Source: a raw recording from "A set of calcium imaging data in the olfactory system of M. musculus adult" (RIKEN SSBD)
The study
The authors use in vivo two-photon GCaMP imaging in adult mice to compare activity during nasal airflow and during odors, in sensory neuron cell bodies, their axon terminals in olfactory bulb glomeruli, and mitral/tufted cells.

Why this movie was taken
It is one trial of many in a series on mechanosensory (airflow) responses, and was not chosen for what it shows. It films olfactory sensory neuron cell bodies in the epithelium (site inferred from the folder name 'OE_odor'; GCaMP variant not recorded). Artificial sniffing runs at one cycle per 0.6 s (inferred). An unnamed odor probably follows; its onset, about 49 s, is not recorded but estimated from sampled trials of the series. Both panels show the same 509 x 24 µm strip, 0.66 µm per displayed pixel. Top: GCaMP fluorescence (gray). Bottom: dF/F against the mean of 42-47 s, blurred: black no change, red to yellow to white increase (+18, +48, +90% or more), blue to cyan decrease (-15, -30%). There are 282 frames, 0.106 s apart, each the mean of 3 scans, covering 30.0-59.8 s of a 60 s recording. Motion and bleaching are uncorrected; airflow may move the tissue.

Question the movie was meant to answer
Does calcium in these cell bodies change during artificial sniffing or the probable odor period, and if so when and in which cells?

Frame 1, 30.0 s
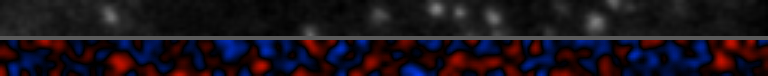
Olfactory sensory neurons sit in the nasal epithelium as small bipolar cells. Each sends a dendrite with odor-sensing cilia to the mucus and an axon to a glomerulus in the olfactory bulb. In mice, each mature neuron typically expresses one odorant receptor type. From other work, receptor binding raises cAMP through Golf and adenylyl cyclase III; cyclic-nucleotide-gated channels then admit calcium, a chloride current adds depolarization, and spiking opens voltage-gated calcium channels in the soma. Some of these neurons also respond to airflow pressure, apparently through the same cAMP cascade. GCaMP reports the resulting somatic calcium, more slowly than the spikes themselves. The trial asks whether sniff airflow, and later a probable odor, drives these cell bodies.

At this point the epithelium shows no clear coordinated response. Roughly eight somata stand out from dimmer tissue, which could reflect more GCaMP, higher resting calcium or better focus, so brightness alone does not mark them as active. The dF/F map mixes weak rises and falls that mostly do not follow these cells, as expected from noise over dim tissue. The rise beside the leftmost bright soma is offset from it, so a slight tissue shift is as plausible as calcium entry. One frame cannot show sniff-locked activity.

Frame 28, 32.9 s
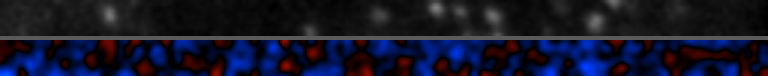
The olfactory sensory neurons show no soma-specific calcium response over these three seconds, nearly five artificial sniff cycles, although the whole strip pulses at the sniff rhythm. Fluorescence of somata and of dim tissue rises and falls together by about 5% either way at one cycle per 0.6 s, while the epithelium shifts across the strip by about 0.2 µm either way at the same rate. This supports the inferred sniff period. Because tissue without visible somata pulses as strongly as the cells, movement or focus change explains it better than spikes in individual neurons. The broad, patchy decrease at 32.9 s is one trough of this cycle.

The lower flank of the bright soma farthest to the right reads below baseline several times, as expected if the cell shifts slightly with each sniff.

This does not rule out airflow sensitivity. In other work, GCaMP6f in these neurons' axons can follow the sniff rhythm (PMC7378796), so a small rhythmic calcium signal could lie within the shared pulse. If sniffing also runs through the baseline period, dF/F would hide a steady level.

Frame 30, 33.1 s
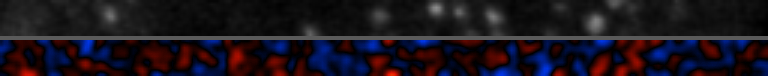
The olfactory sensory neurons still show no calcium response of their own; the epithelium has simply moved from one phase of the sniff cycle to another. The decrease across much of the strip at 32.9 s has given way to a patchwork of weak rises and falls within 0.2 s, about a third of a cycle. Dim tissue goes from roughly 10% below its reference level to about 5% above it, and somata and cell-free stretches change together. A sniff-driven movement or focus change explains this better than many neurons changing calcium at once, with noise adding the fine patches.

The bright soma farthest to the right gives a useful check. It looks rounder and sits very slightly lower than at 32.9 s, and its lower flank has gone from below baseline to mixed. The tissue as a whole has shifted the same way, by about 0.4 µm, which favours displacement over a change in that cell's calcium.

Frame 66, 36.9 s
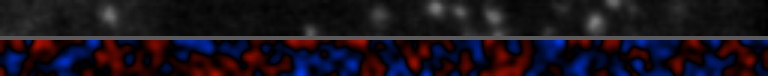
The olfactory sensory neurons remain without a clear calcium response of their own from 33.1 to 36.9 s, roughly six more artificial sniffs. The same somata keep nearly the same mean GCaMP brightness, and none shows the sustained rise and decay expected from a burst of spikes. The field-wide pulse continues at about 5% either way in somata and dim tissue alike. The more widespread weak increases around 35.0-35.6 s fall near its crest, and their break-up by 36.3 s falls on the way to its trough.

The bright soma farthest to the right again changes outline slightly, looking rounder at 35.0 s and slimmer at 36.3 s. Such reversible changes fit the small to-and-fro movement of the epithelium with each sniff.

A pulse shared by cells and tissue between them is what movement would produce. Calcium entering many out-of-focus neurons and processes together could also contribute, and one focal plane cannot separate the two.

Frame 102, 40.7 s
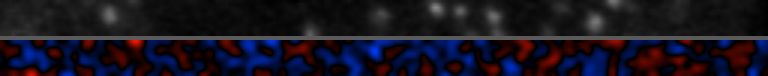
The olfactory sensory neurons still show no sustained or coordinated calcium response of their own by 40.7 s, after about six more sniffs. The leftmost bright soma looks raised at 37.5 s, but only for a single moment: about 0.2 s earlier and later it is back within its noise, and averaged over nearly two seconds its level is no higher than earlier in the movie. This is too brief for the GCaMP rise and decay that follow a burst of spikes. This soma also pulses weakly and out of step with the others, so it can brighten while the rest of the strip is in its sniff trough, as it is at 37.5 s. Noise plus movement is the likeliest reading.

The bright soma farthest to the right turns rounder and dimmer around 39.4 s, with a decrease on its lower side, again during the trough of the sniff-linked pulse. The largest dF/F swings lie in dim tissue without a visible soma, where little signal makes noise look large.

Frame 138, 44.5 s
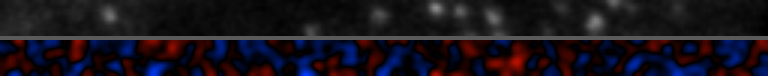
The olfactory sensory neurons still show no distinct calcium response before the probable odor. The one notable change is a weak, broad dF/F rise at 42.6 and 43.3 s. These moments lie one sniff apart and both fall near the crest of the field-wide pulse. The rise overlaps several somata, including the bright one farthest to the right at 42.6 s, but it equally crosses dim tissue between them, and no soma stays raised afterward. If airflow drove individual neurons strongly, the signal should be centred on the somata. Sniff-linked movement or focus change therefore fits better, though weak calcium signals from out-of-focus cells cannot be excluded.

From 42 s the movie is inside its own reference window, so each point's dF/F must average near zero until 47 s. Steady activity driven by sniffing would be hidden here, and only changes within the window can show.

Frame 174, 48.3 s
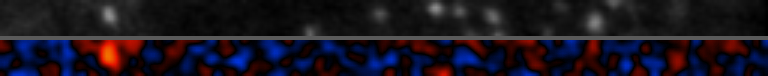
The leftmost bright olfactory sensory neuron now shows the first convincing calcium rise of the movie. Its soma is near baseline through 48.2 s, and by 48.3 s its GCaMP is visibly brighter and dF/F, centred on the cell, reaches roughly +30%. So fast a rise fits a burst of spikes opening voltage-gated calcium channels in the soma. The cell barely moves, the other bright somata show no comparable change, and the tissue as a whole is slightly dimmer, so movement or a field-wide fluctuation is a poor explanation. The weaker rise around it extends toward a faint neighbour and may be out-of-focus light or the start of activity there.

Odor onset is only estimated at about 49 s, so this could be the start of an odor response, with this neuron's receptor binding the odorant. A spontaneous burst is unlikely: in three other trials of the same field this cell begins to rise at the same moment, so its activity is probably tied to a timed stimulus. Whether the signal persists, and whether other cells join, should help identify that stimulus.

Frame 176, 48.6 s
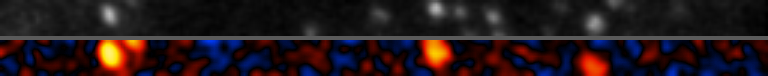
At least four olfactory sensory neurons are now raising their somatic calcium almost together, which makes an isolated burst in the leftmost cell untenable. That cell leads, climbing from about +30% to roughly +65% dF/F. The bright soma near mid-strip is weakly raised at 48.5 s and reaches about +40-45% by 48.6 s, while the bright soma farthest to the right reaches about +25-30%. The faint soma beside the leftmost cell has also jumped to about +40%, as a spot of its own separated by a dip, so it is probably a second neuron and not spillover. All brighten in GCaMP far beyond the sniff-linked pulse, so movement is a poor explanation.

Several other visible somata stay near baseline, including those between the mid-strip and far-right responders. Such selectivity fits odorant reaching neurons with different receptors, and argues against a field-wide artifact. Earlier sniffs produced nothing comparable, so odor probably arrived slightly before the estimated 49 s. The staggered starts could reflect differences in receptor sensitivity, odorant access or detection threshold. The same four cells start within the same few tenths of a second in three other trials of this field, so the stagger is unlikely to be chance.

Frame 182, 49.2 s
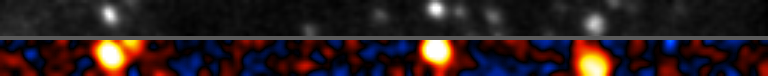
The same four olfactory sensory neurons keep gaining somatic calcium, with no further responder clearly joining, which strengthens the case for a selective odor response. The leftmost cell climbs fastest and passes the +90% display limit at about 48.8 s, so its apparent levelling there comes from the dF/F scale. Its GCaMP goes on rising, though more slowly from about 48.9 s. The mid-strip soma passes the limit at 49.1 s and, being brighter at rest, is now about as bright as the leftmost cell or brighter. The cell farthest to the right climbs less steadily to roughly +75%, with a dip near 48.9 s that may be sniff-linked movement. Its rise is centred about 2 µm below its resting bright spot, an offset found in three other trials too, so it may be a second neuron overlapping the visible one.

The faint neighbour of the leftmost cell reaches about +55%.

No cell falls back to baseline over this interval, about one sniff. Continued spiking, slow GCaMP kinetics or both could sustain the calcium signal. The somata between the mid-strip and far-right responders remain near baseline, probably because their receptors bind this odor poorly.

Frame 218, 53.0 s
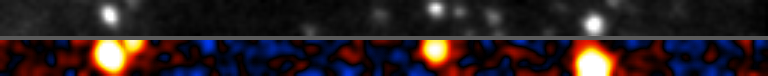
The responding olfactory sensory neurons now follow different time courses, although all hold raised somatic calcium for nearly four seconds, about six sniffs. The mid-strip soma peaks first, near 49.3 s, then declines to roughly +80% by 53.0 s. The leftmost cell climbs until about 51.5 s and the far-right cell until about 52 s, both above the +90% display limit, so their peaks show only in the GCaMP brightness. The leftmost cell's faint neighbour climbs slowly too, reaching the display limit around 51-52 s, and has just begun to fall.

Adaptation is a probable cause of the mid-strip decline: in other work, calcium-calmodulin inhibits the CNG channels during prolonged cAMP (PMC7198493). Changing odor access or a small focus shift could contribute. Since the leftmost and far-right cells were still rising as the mid-strip soma fell, odor withdrawal alone explains this poorly.

The other clearly visible somata remain near baseline, so the response stays selective. A sniff-rate ripple continues, but non-responding somata and dim tissue show it at the same size as before odor, so it is mostly shared movement. Any calcium pulse with each odor-laden sniff must be small beside the sustained rise.

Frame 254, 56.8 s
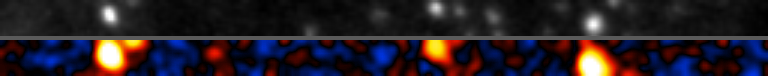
All four responding neurons are still above their pre-odor calcium at 56.8 s, but the response is now waning at different rates. The mid-strip soma falls from roughly +80% to about +50%, and its GCaMP visibly dims. The leftmost cell's faint neighbour falls as clearly, from about +80% to +50%. The far-right and leftmost cells lose only about 15% of their rise and stay beyond the display limit. The far-right cell's decline is gradual, and its fluctuations, including the low reading at 54.9 s, follow the sniff-linked movement.

The mid-strip decline spans several seconds, slower than GCaMP decay alone would usually be, so calcium probably still enters while extrusion and adaptation reduce it. Falling odor concentration could contribute, with cells whose receptors bind more weakly dropping first, but odor offset is not recorded. The weak, patchy decreases in dim tissue at 56.8 s coincide with a sniff trough and are not evidence of bleaching.

A faint soma at the edge of the strip, about 20 µm from the far-right responder, has crept up to roughly +25-30% GCaMP. It may be a slow fifth responder; the other visible somata stay near baseline.

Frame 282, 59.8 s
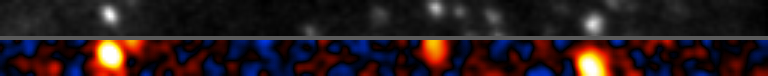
The responding olfactory sensory neurons keep losing calcium slowly and unevenly, but none returns to baseline before the movie ends, about 11 s after the responses began. Averaged over whole sniffs, the mid-strip soma declines slowly from about +50% to +40-45%. Its dip at 57.4 s and apparent recovery at 58.3 s fall at a trough and a crest of the sniff-linked pulse, so they are movement and not renewed firing. The cell farthest to the right fades gradually, with its low readings at 59.3 and 59.8 s exaggerated by the same troughs, and both it and the leftmost cell stay around or beyond the display limit. By the end these two keep roughly two-thirds to three-quarters of their peak rise, while the mid-strip soma and the leftmost cell's faint neighbour keep under two-fifths. Residual odor, continuing transduction or slow calcium removal could sustain these signals.

Dim tissue shows no lasting decrease, so bleaching is negligible here.

Overall, this trial shows a selective, probably odor-driven response in four neurons and perhaps a slow, faint fifth at the strip's edge. Earlier airflow moved or dimmed the whole field with each sniff but evoked no soma-specific change. A steady or small sniff-locked calcium signal could still be hidden.

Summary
Olfactory sensory neurons turn receptor binding into cAMP, channel opening and spikes, and GCaMP reports the calcium that then builds up in the soma. From 30.0 s to just before 48.3 s the visible somata showed no calcium response of their own. The whole strip, dim tissue included, pulsed by about 5% either way once per 0.6 s and shifted by about 0.2 µm, confirming a rhythm at the inferred sniff rate but pointing mainly to tissue movement. The leftmost cell rose by 48.3 s (about +30%), and its faint neighbour, the mid-strip soma and the far-right soma were all clearly raised by 48.6 s, while most other visible somata stayed near baseline. The mid-strip soma peaked near 49.3 s, the other three only near 51.5-52.5 s. By 59.8 s the leftmost and far-right cells kept roughly two-thirds to three-quarters of their peak rise, the mid-strip soma and the faint neighbour under two-fifths. Adaptation or falling odor could explain the decline. Selective receptor binding probably explains which cells responded.

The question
For the probable odor period the answer is clear: calcium rises in four somata, starting at 48.3-48.6 s and lasting to 59.8 s, with a possible faint fifth that creeps up from about 50-52 s. The frames at 48.3, 48.6, 49.2 and 59.8 s show the main response. Three other trials of the same field show the same four cells starting within about 0.1 s of these times, so the response is locked to a timed stimulus and is not spontaneous. Calling that stimulus odor remains an inference, because its timing is not recorded and there is no no-odor control. For sniffing alone, a sniff-locked signal exists, but cells and dim tissue share it at similar size and it does not grow in non-responding cells during odor, so it gives no evidence for particular airflow-sensitive cells. It does not establish insensitivity either: steady activation would be hidden in the baseline, and small calcium pulses could lie within the movement signal.

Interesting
1. Onset, peak and persistence are separate. The mid-strip cell starts just after the leftmost one, peaks two seconds before it and fades most. The leftmost cell's faint neighbour climbs slowly but fades as much as the mid-strip cell. The same pattern in three other trials makes it a reliable property of these cells, perhaps through receptor affinity, adaptation or odor access; its cause is unknown. Several concentrations with recorded odor timing would test this.

2. The far-right response is centred about 2 µm from that soma's resting bright spot, in this and three other trials. Two overlapping neurons, only one of them responsive, could explain it. Confidence is moderate; volumetric imaging would settle it.

3. A faint soma at the strip's edge near the far-right cell rises slowly to about +25-30%, and a spot there rises in the other trials too. It may be a weakly tuned fifth responder, or an out-of-focus one. Confidence is moderate, since the edge cuts it off. A larger field and an odor panel would help.

